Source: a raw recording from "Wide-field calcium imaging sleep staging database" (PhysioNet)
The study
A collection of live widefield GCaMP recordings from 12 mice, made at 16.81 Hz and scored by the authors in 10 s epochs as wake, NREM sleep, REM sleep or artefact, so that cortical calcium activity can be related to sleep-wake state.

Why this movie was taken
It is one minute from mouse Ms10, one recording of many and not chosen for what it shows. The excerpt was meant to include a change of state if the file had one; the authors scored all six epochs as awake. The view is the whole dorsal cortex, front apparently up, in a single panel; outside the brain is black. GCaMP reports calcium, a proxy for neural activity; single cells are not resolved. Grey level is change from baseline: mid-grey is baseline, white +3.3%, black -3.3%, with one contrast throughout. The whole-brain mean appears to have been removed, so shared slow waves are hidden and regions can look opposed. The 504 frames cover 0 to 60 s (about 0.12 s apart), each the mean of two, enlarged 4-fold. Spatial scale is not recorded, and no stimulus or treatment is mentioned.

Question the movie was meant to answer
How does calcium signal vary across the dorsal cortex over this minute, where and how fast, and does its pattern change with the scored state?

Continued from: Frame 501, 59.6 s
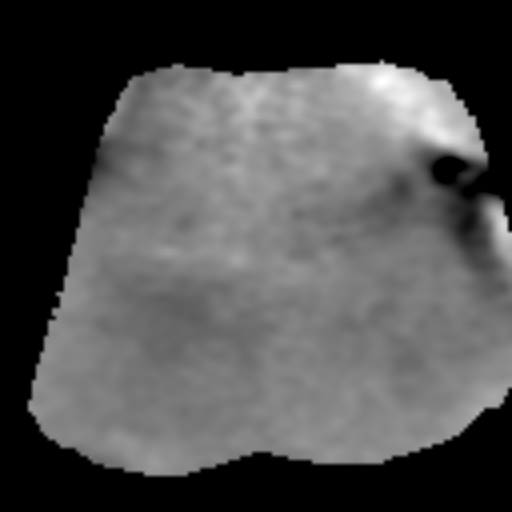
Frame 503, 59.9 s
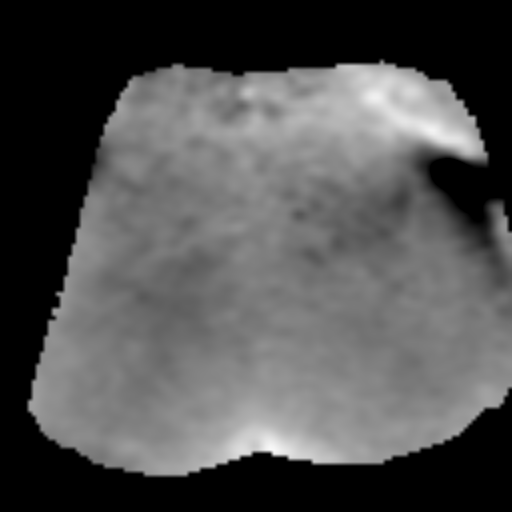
The mouse's brain and vessels probably stay displaced as the minute ends, so little of this change can be assigned to neurons. The anterolateral low merges into one saturated patch by 59.8 s and persists, while the bright sliver beside it nearly vanishes and then partly returns. Frontal brightness, broad at 59.8 s, narrows by 59.9 s to a ridge along the low's border, again as a shifted boundary would look.

The posterior midline, dark at 59.5 s, now brightens sharply. Retrosplenial neurons could contribute, but a reversal within 0.4 s beside the sagittal sinus favours a moving vessel or changing blood content. Small dark spots near the frontal midline and in central cortex fit displaced vessels too.

Central sensorimotor cortex on the deep-low side dips more broadly, perhaps as firing falls, though motion or mean removal could do this. The opposite parietal low persists, so the softening I noted was uneven. The movie stops before recovery, with all six epochs scored wake.

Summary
Cortical areas linked by callosal and thalamic connections change activity together, and GCaMP reports their pooled calcium, with vessels and motion mixed in. In this awake mouse, the cortex repeatedly entered a front-to-back split: sensorimotor or frontal cortex above baseline, parietal areas on both sides below it (0, 4.1, 7.1, 11.9, 19.4, 27.2, 31.8, 39.4 s; weaker at 49.0 and 59.4 s). It built or lost this pattern over roughly half a second to two seconds. Between splits, frontal, probably motor, cortex often fell below baseline (about 10-11, 14-15, 20-21, 24, 28-30, 42-47, 52-54 and 55-57 s), usually more in one hemisphere, and central cortex sank on both sides near 15 and 43 s. Lateral sensorimotor patches rose on both sides at 33.8 s and on one side at 58.1 s.

At least sixteen abrupt disturbances, one or more in every epoch, punctuated this cycle; the largest came at 12, 15.1, 27.1, 39.6, 51.2, 54.8 and 59.5 s. Most brought a fast low at one anterolateral edge or streaked lows with frontal brightness, within about 0.1-0.2 s, probably as movement displaced brain and vessels. Unless another disturbance intervened or the movie ended, deep edge lows rebounded bright within about three seconds, which fits blood volume or filtering. Two other recordings of this mouse show large swings at the same edge and one of another mouse does not, so a local property of this preparation probably adds to them.

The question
The movie answers this partly. It shows regional variation well: frontal, central and parietal cortex differ by one or two percent and reorganise over about 0.5 to several seconds (0, 33.6 and 42.9 s), with some longer frontal lows (44-48 s). The largest and fastest changes, at the anterolateral edge and during the disturbances (12.2, 59.9 s), are probably not mainly neuronal. Mean removal hides shared waves and, as known from mouse optical imaging, enforces some opposition between regions (PMC3024435). The movie cannot say whether the pattern changes with scored state, because all six epochs are wake. It shows only that varied patterns occur within that one label, with similar spatial contrast in each epoch.

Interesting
1. Frontal lows on the deep-low side followed some disturbances by about one second (4.1, 9.2, 27.1, 51.2, 54.8 s), but not most others. Motor firing may fall after movement, or a delayed blood-volume rise may absorb fluorescence; even calcium-insensitive GFP changes across dorsal cortex at locomotion onset (PMC12119086). Confidence is low to moderate, since the link barely exceeds chance in one minute. Simultaneous reflectance imaging and body video could separate the causes.

2. Splits did not predict disturbances: a clear one preceded five of sixteen, about what its share of the minute would give. Sensorimotor cortex may still be active before particular movements, such as those at 12 and 39.6 s, but this minute gives no support for a rule. Aligning many recordings to muscle activity, against shuffled times, would test it.

3. Lateral patches peaked about half a second after disturbances at 33.3 s (both sides) and 57.5 s (one side), rising and fading more slowly than the streaks. They are moderately likely to be neuronal, perhaps bilateral versus one-sided whisker or limb input during movement. Whisker and paw video with sensory maps would test this.

